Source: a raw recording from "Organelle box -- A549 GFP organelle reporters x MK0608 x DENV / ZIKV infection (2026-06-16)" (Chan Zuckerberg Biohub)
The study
Live A549 human lung adenocarcinoma cells carry one GFP organelle marker and one mCherry virus reporter. Wells are uninfected or infected, with MK-0608 (an inhibitor of viral genome replication) or DMSO vehicle.

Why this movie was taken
It is one of 16 fields of the Zika virus plus DMSO condition; wells with this marker also cover uninfected DMSO, uninfected MK-0608 (30 uM) and Zika plus MK-0608. It was not chosen for what it shows. Top left: GFP-G3BP1, a stress-granule marker (maximum projection, perhaps not the whole cell depth). Top right: label-free phase, one plane. Bottom left: mCherry pAL17, a ZIKV translocation sensor; from general knowledge, not the record, such sensors are anchored in the endoplasmic reticulum and enter the nucleus once cut by the viral protease. Bottom right: merge, GFP green, mCherry magenta. Four frames at 0, 6, 12 and 18 h after the first, which was a few hours after virus addition; dose not given. 0.353 µm per pixel. Gamma 0.7, fixed contrast; bright parts can saturate. No correction for bleaching, drift or focus. Cells can move, divide or detach unseen between frames.

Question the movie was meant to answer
Do the distributions of G3BP1 and the virus sensor change over 18 h in Zika-infected, vehicle-treated cells, and if so in which cells and when?

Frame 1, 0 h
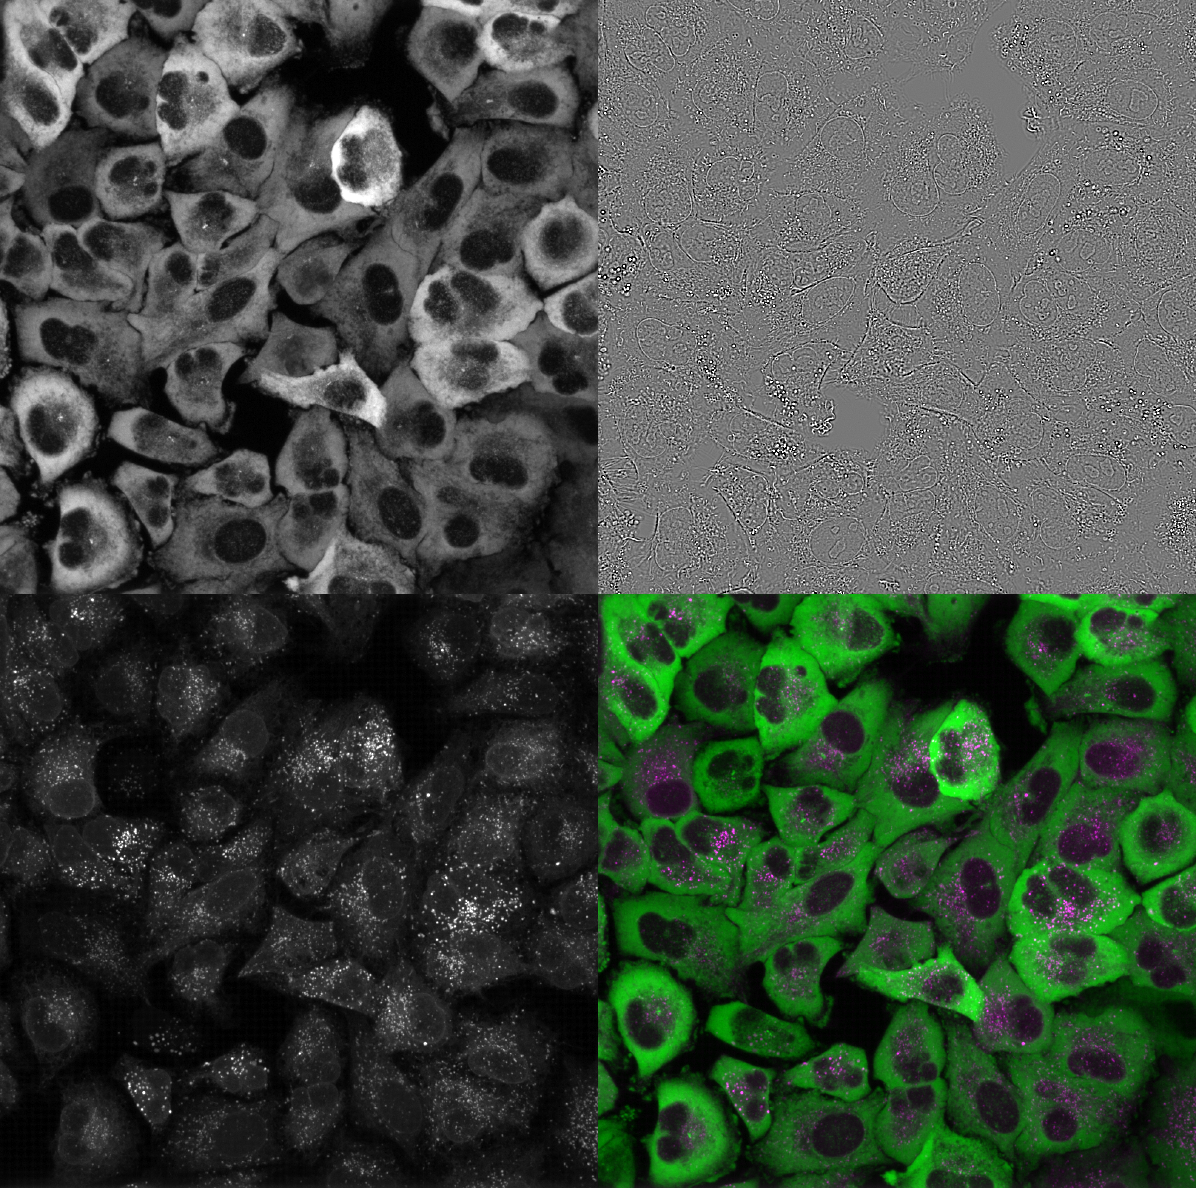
These A549 lung carcinoma cells let us watch a host stress protein and a viral protease in the same cell. G3BP1 is an RNA-binding protein that normally stays dispersed in the cytoplasm. When translation initiation stalls and mRNAs come off ribosomes, it can condense with them into stress granules. Zika replicates on ER membranes, where its NS2B-NS3 protease cuts the viral polyprotein. The pAL17 sensor should sit on that ER and release mCherry to the nucleus once cut. With only DMSO present, nothing blocks genome replication, so the protease can build up. In other work, flaviviruses often suppress stress granules, so infection need not produce them.

At this point the cells look largely unstressed. G3BP1 fills the cytoplasm smoothly and is excluded from nuclei, many of them lobed or multiple, with only a few small bright specks in some cells, too sparse to call a stress-granule response. Its level differs widely between neighbours, probably from uneven expression. The sensor outlines some nuclear envelopes, as an ER protein should, and gathers in juxtanuclear puncta, probably lysosomes holding acid-resistant mCherry. Nuclei are mostly dark, with a faint signal in a few, so there is no clear sign of widespread cleavage yet. That fits early infection, but does not show which cells carry virus.

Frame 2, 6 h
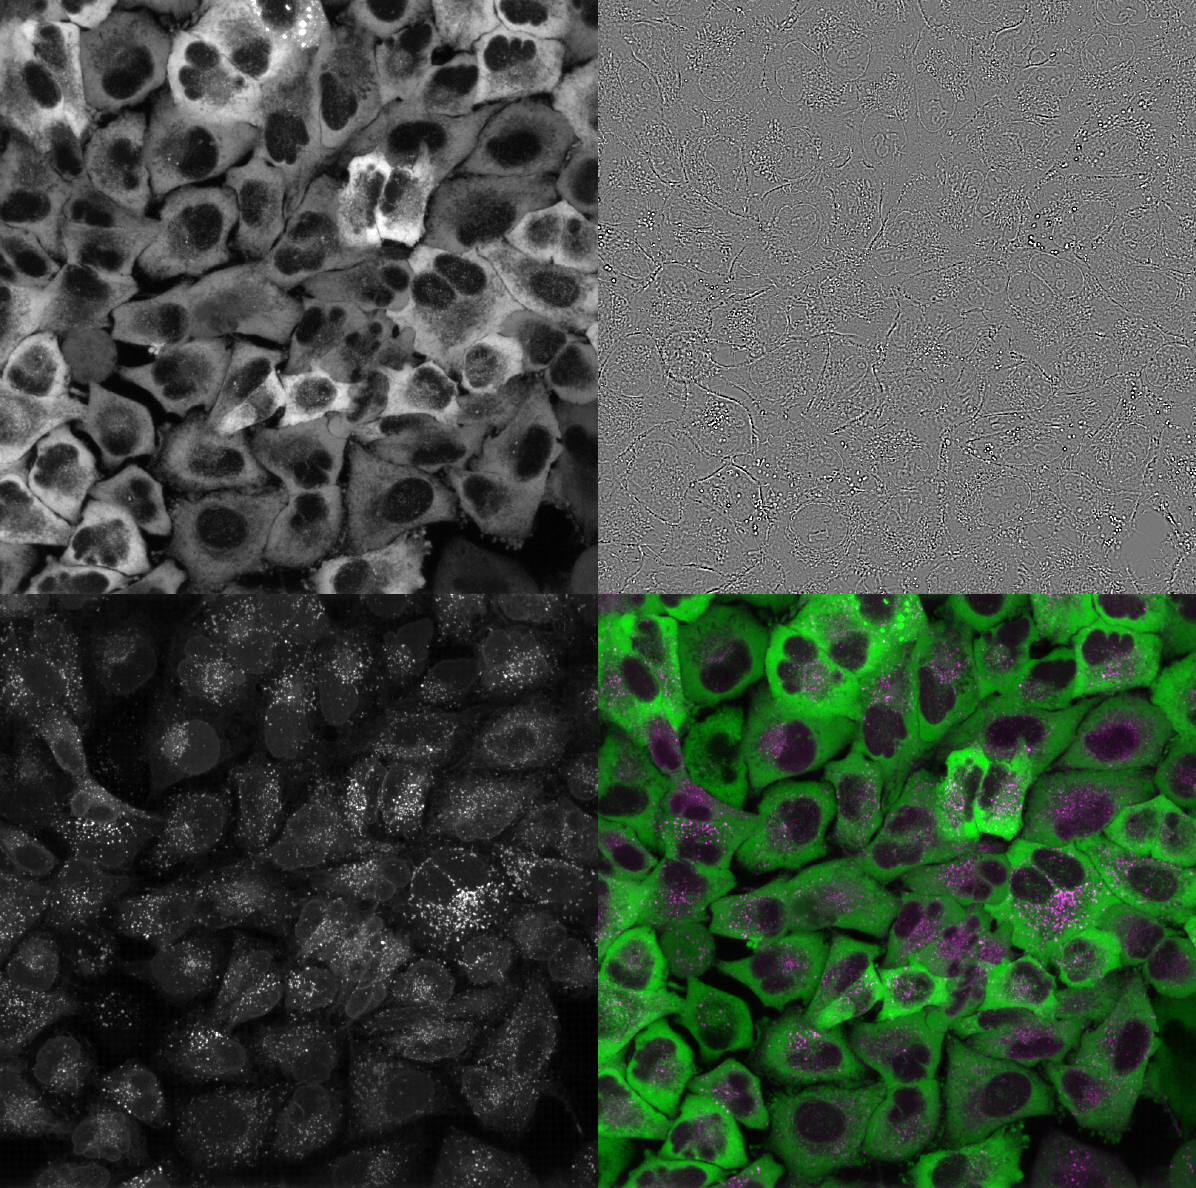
The layer is still growing and spreading, with no coordinated stress-granule response. Cells have closed most of the gaps seen at 0 h. Two adjoining cells with very high G3BP1 now lie near where the single brightest cell was, and are probably its daughters, though the division fell between frames. One rounded cell shows G3BP1 throughout with no dark nucleus, which could be mitosis or early detachment.

G3BP1 remains smooth in nearly all cells. The exception is a cell at the top edge holding several large, round G3BP1 bodies. They could be stress granules, but condensates caused by high expression are as plausible, and nothing here ties them to virus.

The sensor still marks nuclear envelopes and juxtanuclear puncta. A few cells have a faint, even nuclear haze, but some did at 0 h too, and out-of-focus ER could add to it. Protease activity is therefore either still too low to shift the sensor clearly or limited to a few cells; these frames cannot identify infected ones.

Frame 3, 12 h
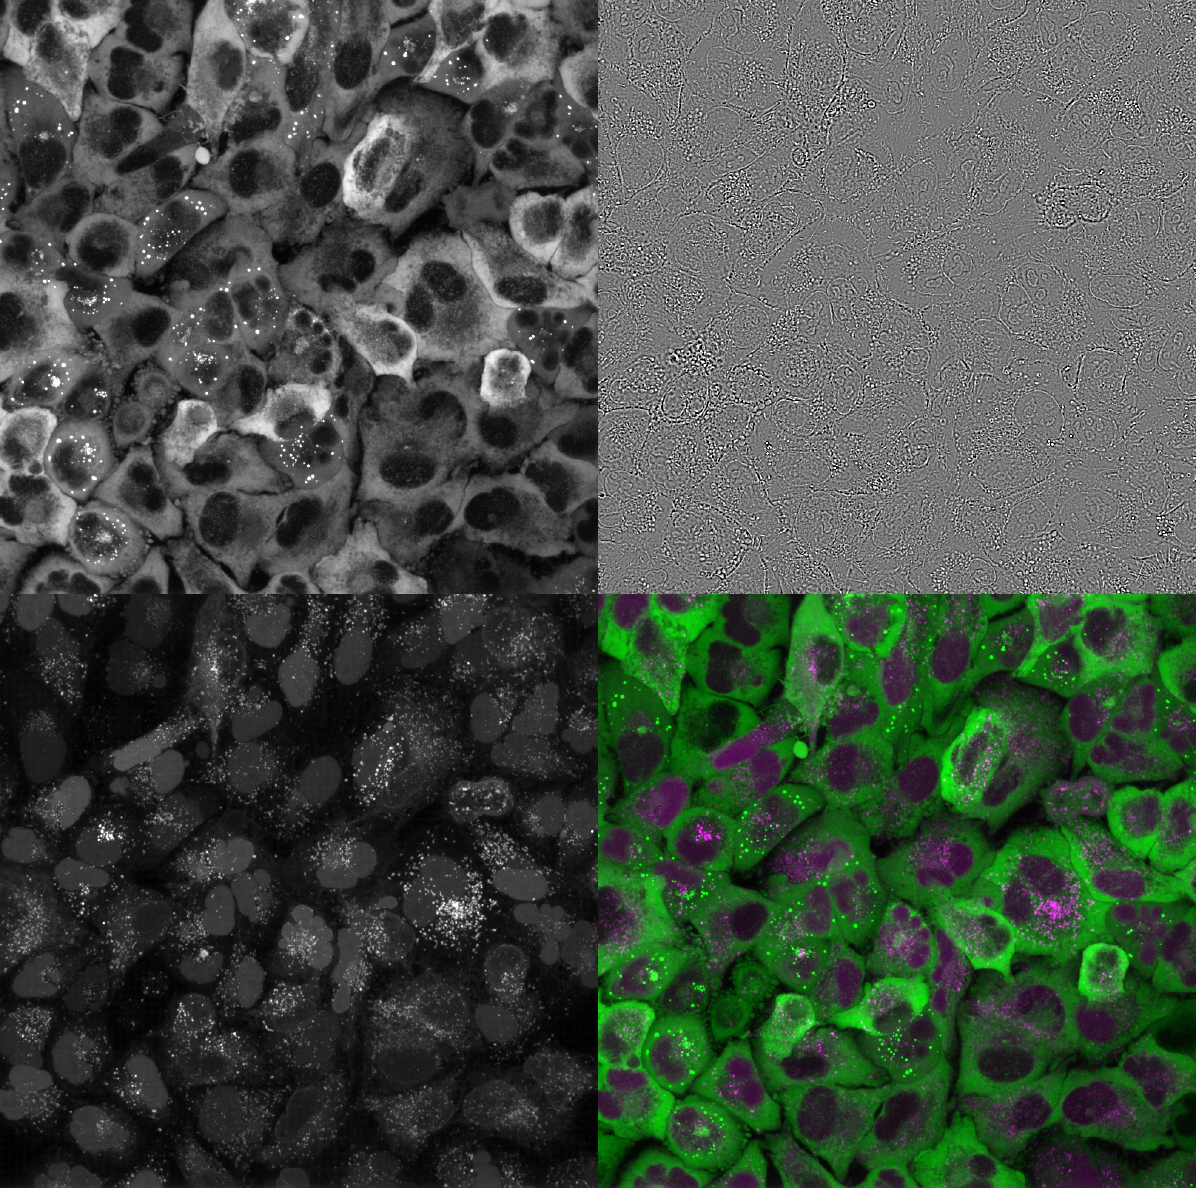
Zika's protease now appears active across much of the layer, and a smaller set of cells has begun condensing G3BP1. Many nuclei that were dark at 6 h are evenly filled with mCherry, including all lobes of some multilobed ones, while the nuclear-envelope outline has faded. That is what release of the sensor from the ER predicts, and is too widespread and uniform for out-of-focus ER. Juxtanuclear puncta persist, so they are poor evidence of cleavage.

About twenty cells hold bright, round G3BP1 bodies, some also clustered beside the nucleus. Most lie in one half of the field, but others sit along the top and the opposite edge. The brightest G3BP1 cells mostly stay smooth, so high expression alone is a weak explanation. Double-stranded viral RNA could drive this by activating PKR, which stalls translation and makes stress granules, or RNase L, whose small round G3BP1-positive bodies are the usual response to such RNA in A549 cells (PMC10830107); G3BP1 alone cannot separate the two.

Nearly all the cells with bodies also have sensor in the nucleus, which ties condensation to infected cells. Yet many filled nuclei sit in smooth cytoplasm, so cleavage does not by itself bring bodies; viral suppression or transient assembly could explain that. The six-hour gap hides which came first. One cell, pinched at the waist with ER around two separated chromosome masses, is probably finishing mitosis, so division continues.

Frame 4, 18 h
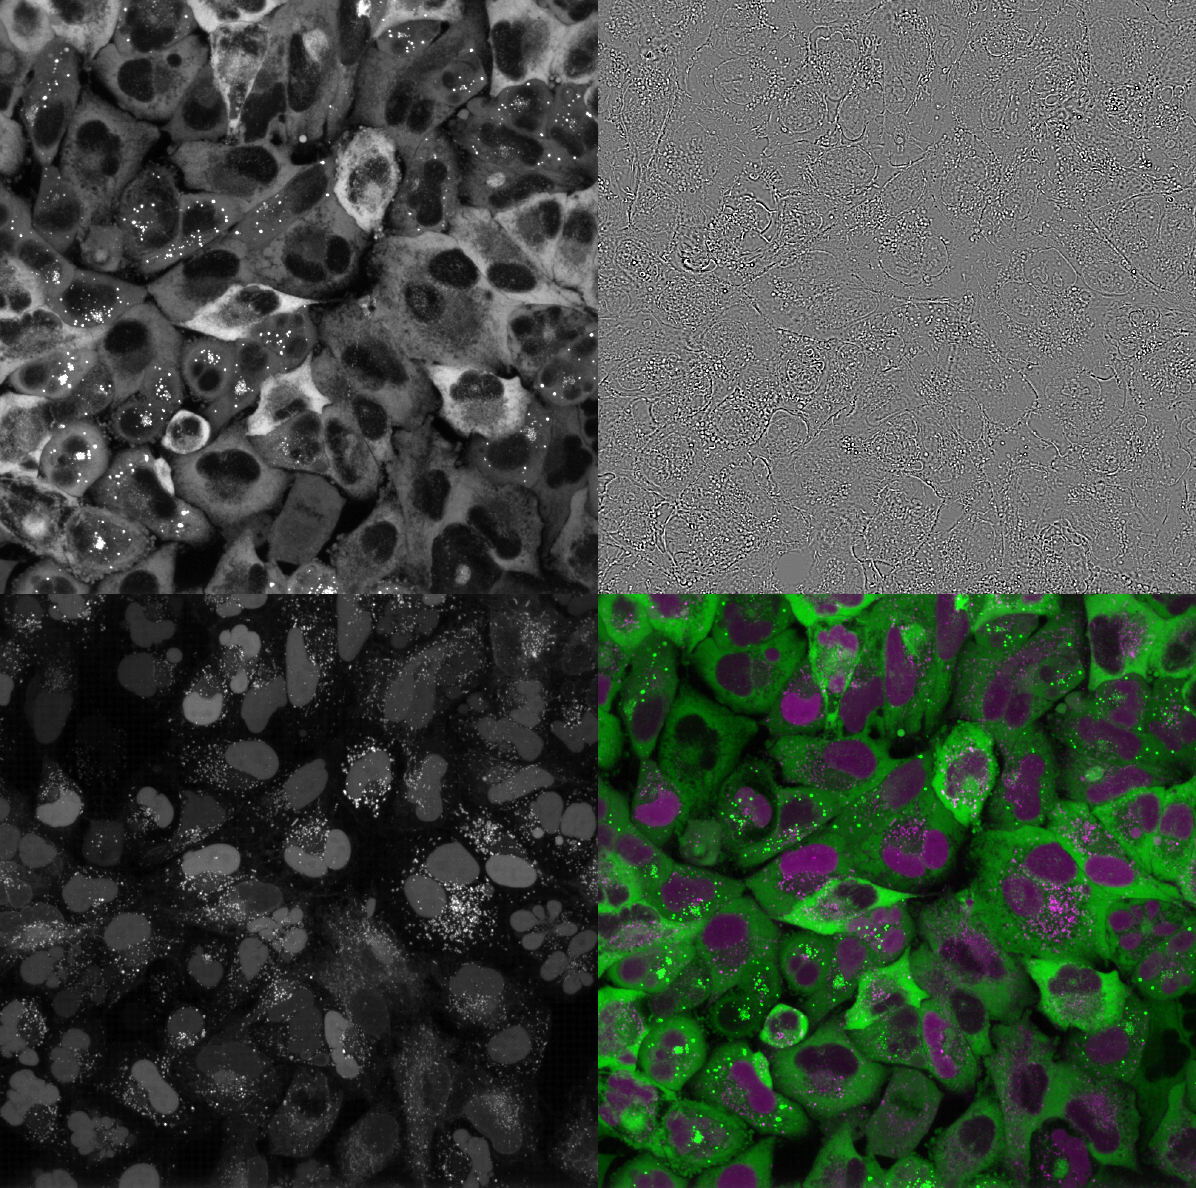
Zika's protease has kept releasing the sensor: nuclear mCherry is brighter in many cells, against little cytoplasmic haze. In one large binucleate cell, recognisable since the start, both nuclei have gone from dark at 6 h to about twice as bright at 12 h and nearly four times now, while its G3BP1 stays smooth, strengthening the case that cleavage alone does not bring bodies. Some of the brightest nuclei belong to smooth cells. Other nuclei remain dim or dark, perhaps through later infection, no infection or low sensor expression; one dark nucleus lies in a cell full of G3BP1 bodies, so the sensor probably misses some infected cells.

Cells with bodies are about as many as at 12 h, or slightly more, and again nearly all have nuclear sensor. In several that seem to have stayed in place, the cluster beside the nucleus has become denser and brighter without clearly spreading, and in two of them fewer bodies remain scattered, as expected if granules fuse or are gathered along microtubules. One multilobed cell, probably the same as at 12 h, now holds only fine specks, hinting at partial disassembly. Diffuse G3BP1 has also dimmed in this layer, including the smooth binucleate cell, so condensation alone does not explain it; reduced synthesis is one possibility.

Sampled fields of uninfected wells show neither nuclear filling nor a rise in bodies over the same 18 h, and MK-0608 delays and reduces both in infected cells, so both changes probably depend on viral replication. PKR or RNase L remain possible links. The layer remains largely attached, and one cell with no dark nucleus and a central band looks like metaphase, so there is no widespread death yet.

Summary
These A549 cells report two sides of an infection. The pAL17 sensor should stay on the ER until Zika's NS2B-NS3 protease cuts it and mCherry enters the nucleus. G3BP1 stays dispersed until stalled translation or RNA decay lets it condense with RNA into granules. At 0 and 6 h most cells had smooth G3BP1, and the sensor marked nuclear envelopes and juxtanuclear puncta, so protease activity was low or confined to few cells. By 12 h many nuclei had filled evenly and the envelope outline had faded, as expected if protease released the ER pool. About twenty cells, mostly but not only in one half of the field, also held round G3BP1 bodies: stress granules or RNase L-dependent bodies. By 18 h many nuclei were brighter, cells with bodies were about as many or slightly more, and some juxtanuclear clusters were denser, while diffuse G3BP1 had dimmed. Smooth cytoplasm persisted in many cells with filled nuclei. The layer stayed largely attached, some cells still dividing, without widespread death.

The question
Both distributions changed. The sensor shift is clear: comparing 6 with 12 h places it in that interval across many cells, and 18 h shows it strengthening, while some nuclei stay dim or dark. G3BP1 condensed in a smaller group at 12 h and stayed condensed in a similar or slightly larger group at 18 h; one cell already held large bodies at 6 h. Nearly all cells with bodies have filled nuclei (18 of 20 judged at 12 h, 20 of 23 at 18 h), but many filled nuclei lie in smooth cytoplasm. Six-hour gaps and uncertain cell identities hide which change came first. Sampled fields of the uninfected wells, with DMSO or MK-0608, show neither change over 18 h. Infected fields with MK-0608 show little of either at 12 h and a partial, uneven response at 18 h. That supports viral replication as the cause of both, though each condition was one well and only one or two fields were compared.

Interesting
1. The brightest G3BP1 cells here mostly stay smooth while dimmer neighbours form bodies, and bright uninfected cells stay smooth too. I am moderately sure of the pattern, not its cause: the early exception here is a bright cell, some bright cells under MK-0608 do form bodies, and condensation or loss of G3BP1 may itself dim the diffuse pool. Single-cell tracking with dsRNA and phospho-eIF2α staining, plus PKR and RNase L knockouts, would test this.

2. The bodies may not be classical stress granules. Wild-type A549 cells usually answer double-stranded RNA with small, round RNase L-dependent bodies that contain G3BP1, yet 10% of Zika-infected A549 cells were reported with stress granules at 24 h (PMC10830107). Some clusters here tightened beside the nucleus from 12 to 18 h, and one cell may have lost its bodies; confidence is moderate. PABPC1 FRAP and RNase L knockout would identify them; imaging every few minutes with nocodazole would separate fusion, transport and repeated assembly.

3. At 18 h a few sensor-filled nuclei look curved or indented around adjacent cytoplasm. Zika builds a ring-shaped ER replication compartment beside the nucleus in other human cells (PMC13517270), which could press on it. But lobed nuclei were present at 0 h and lobed or indented ones are common in uninfected wells, so confidence is very low. NS3 or dsRNA staining with measured nuclear shape would test it.

